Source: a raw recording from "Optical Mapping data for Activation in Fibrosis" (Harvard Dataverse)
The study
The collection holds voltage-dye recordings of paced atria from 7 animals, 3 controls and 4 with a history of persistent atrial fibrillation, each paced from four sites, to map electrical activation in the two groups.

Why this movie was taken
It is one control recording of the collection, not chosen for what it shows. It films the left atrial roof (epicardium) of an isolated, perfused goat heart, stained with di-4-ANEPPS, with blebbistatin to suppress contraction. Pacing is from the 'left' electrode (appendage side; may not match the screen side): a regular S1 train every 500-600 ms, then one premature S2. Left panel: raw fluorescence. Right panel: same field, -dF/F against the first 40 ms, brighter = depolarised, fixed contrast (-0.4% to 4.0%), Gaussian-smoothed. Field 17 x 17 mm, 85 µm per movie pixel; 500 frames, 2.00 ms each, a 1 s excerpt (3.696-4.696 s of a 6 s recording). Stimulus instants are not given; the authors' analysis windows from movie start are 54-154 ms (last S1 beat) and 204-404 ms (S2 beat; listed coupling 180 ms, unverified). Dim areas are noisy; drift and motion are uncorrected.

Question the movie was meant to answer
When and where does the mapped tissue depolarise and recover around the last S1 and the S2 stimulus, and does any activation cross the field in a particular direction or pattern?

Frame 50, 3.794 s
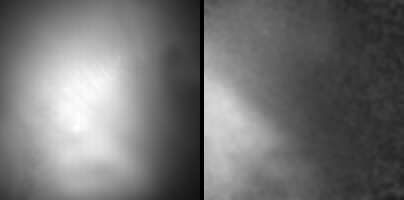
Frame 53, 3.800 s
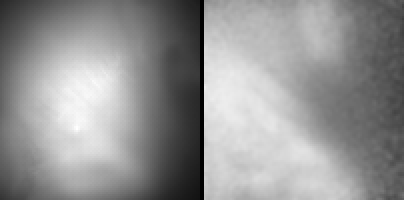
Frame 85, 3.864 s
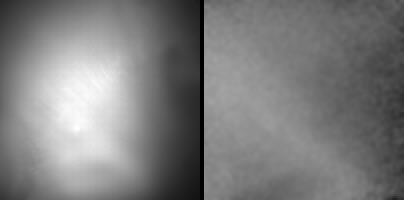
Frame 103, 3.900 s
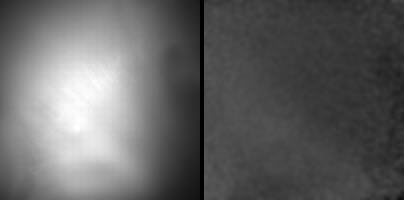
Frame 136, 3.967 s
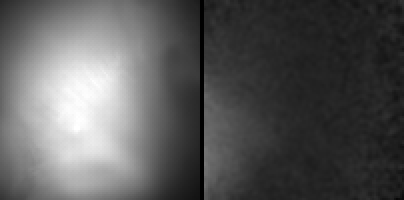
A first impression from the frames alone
The same muscle fires almost at once in paced beats but is crossed slowly by the third beat. Seen: beyond the border, S1 and S2 bring several millimetres to half peak within about 2 ms (apparent speed above 2.5 m/s). In the third beat an oblique front creeps through the same muscle at about 0.3 m/s. Established: simple anisotropy gives similar speeds for opposite directions along one axis, so such asymmetry suggests different layers or entry points. Inference: paced waves run ahead in a deeper or parallel bundle and excite the surface broadly, while the third beat travels mainly in the surface layer across fibres. This would be direction-dependent coupling between layers in a control atrium.

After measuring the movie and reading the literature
Atrial wave speed depends on direction of arrival
In one healthy goat heart, two beats paced from the left pass over a patch of left-atrial muscle at an apparent 1.7-1.8 m/s while one later beat, starting at the top of the field, crosses it at 0.3 m/s; travel along versus across the likely fibre direction can account for this, and a deeper fast layer is neither needed nor excluded.

The speed contrast is real, but its cause is untested: this heart's other pacing sites, endocardial recordings and histology were not available.

In this control left atrial roof, 2 of 2 paced beats bring the muscle above the oblique border to half peak almost together: about 7 mm along a line across the later front within roughly 1.2 ms. The single third beat needs about 17 ms. The unsmoothed raw panel agrees and is unsaturated there. Over a 3.4 x 4.8 mm zone the half-peak speeds are 1.70, 1.82 and 0.30 m/s. Maximum slope, the first reader's own refutation test, gives 2.25, 2.37 and 0.25 m/s. Light averaging over depth and 10-15 ms upstrokes could inflate the paced value, but cannot alone explain the contrast, because the same pixels resolve the slow front. The reader's figure of more than 2.5 m/s is apparent speed along one line.

The argument for layers assumed opposite directions on one axis. They are not: the paced waves run roughly rightward, the third beat down and left, about 125 degrees apart in the zone. The slow front lies parallel to faint diagonal striae. If these mark fibres, the third beat is crossing them; along them it spreads at 1.2-1.9 m/s at 30-50% of peak, close to the paced 1.9-2.1, though slower late in the upstroke. Rate is excluded: S2, at 180 ms, matches S1, and the slow beat follows 538 ms of rest.

A thin sheet with fibres along the striae does not fit the paced maps with one entry. With two entries at 1.9/0.4 m/s it fits to 0.84-0.91 ms, as well as an unconstrained sheet. Its sources lie at the search limits, and that fibre speed is high, so this shows sufficiency, not truth. Some features still lean towards depth: a finger at the top margin in paced beats where the third beat later emerges, diffuse early brightening below, and slightly different upstroke shapes. Scatter and collision can also shape upstrokes (PMC4400155).

No other movie of 5 repeats it clearly. Only 2 contain a third beat: one, after AF, has a weaker form confounded by a slow S2; the other, artefact-prone, shows none overall. So the claim covers one heart. The source paper, PMC8496790, reports direction-dependent conduction between pacing sites, analyses only S1 and S2, and lists fibre orientation as unknown. What is left as new is one control example; the layered reading stays possible at about 20%.

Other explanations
1. Fast deeper or parallel bundle exciting the surface broadly in paced beats (about 25%; the reader's reading).
FOR: the free single-sheet fits need fast axes about 104 degrees apart; the 1.9 m/s needed is high; a finger at the top margin leads late in the paced upstroke with local direction reversed (-157 degrees), where the third beat later emerges; in the third beat the lower left brightens diffusely with two-step upstrokes; level at maximum slope in the zone 0.60/0.59 paced against 0.52.
AGAINST: a two-entry sheet fits equally well; no endocardial data; the 0.60/0.52 values overlap between points and are altered by scatter and collision; the third beat is fast along the striae too.

2. Threshold, smoothing or scattered light as the main cause (about 5%). Against: thresholds, maximum slope and raw panel agree, and the same optics resolve a 0.3 m/s front in the same pixels. Depth and lateral averaging may inflate paced speed: upstrokes last 10-15 ms, longer than the delays compared, and speed varies 1.3-2.4 m/s with the criterion.

3. Rate or recovery (about 1%). Against: S2 at about 180 ms equals S1, and the slow beat follows 538 ms of rest.

4. Motion or drift (about 1%). Against: S1 and S2 reproduce each other. Remainder mixed, about 3%.

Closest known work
Nearest, opened: PMC8496790. Same: goat left atrial roof, same collection (inferred), direction-dependent conduction, unaltered S1/S2 in controls. Differs: compares pacing sites, threshold 0.2 m/s, does not use the later beat. Left as new: one control example in which paced and later beats cross the same pixels at about six-fold different apparent speeds.

PMC7074567 (opened, passages): human endo-epicardial mapping; ectopic beats raise layer asynchrony, with wavefront direction and transverse slowing discussed. Differs: mainly right atrium, electrodes, premature beats.

PMC5612260 (opened, passages): direction-dependent left atrial conduction in paroxysmal AF with normal voltage; clinical scale.

PMC4400155 (opened, passages): optical upstroke depends on depth and lateral scatter and on pacing site; rabbit ventricle, near-infrared dye.

PMC7047215, PMC11584087 (search abstracts only): models of endo-epicardial dissociation and breakthrough in AF. PMC7496276 (not available): direction- and rate-dependent fractionation case, cited by the source.

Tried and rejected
- Threshold artefact: 15-85% and maximum slope all keep the contrast.
- Display smoothing and saturation: raw panel agrees, boxes not saturated.
- Rate dependence: S2 equals S1.
- Reader's premise of opposite directions on one axis: measured about 90-125 degrees apart.
- My own argument that a thin sheet cannot fit: true for one entry only; two entries fit, so it was dropped as evidence for layers.
- Level at maximum slope as a depth gauge: suggestive only.

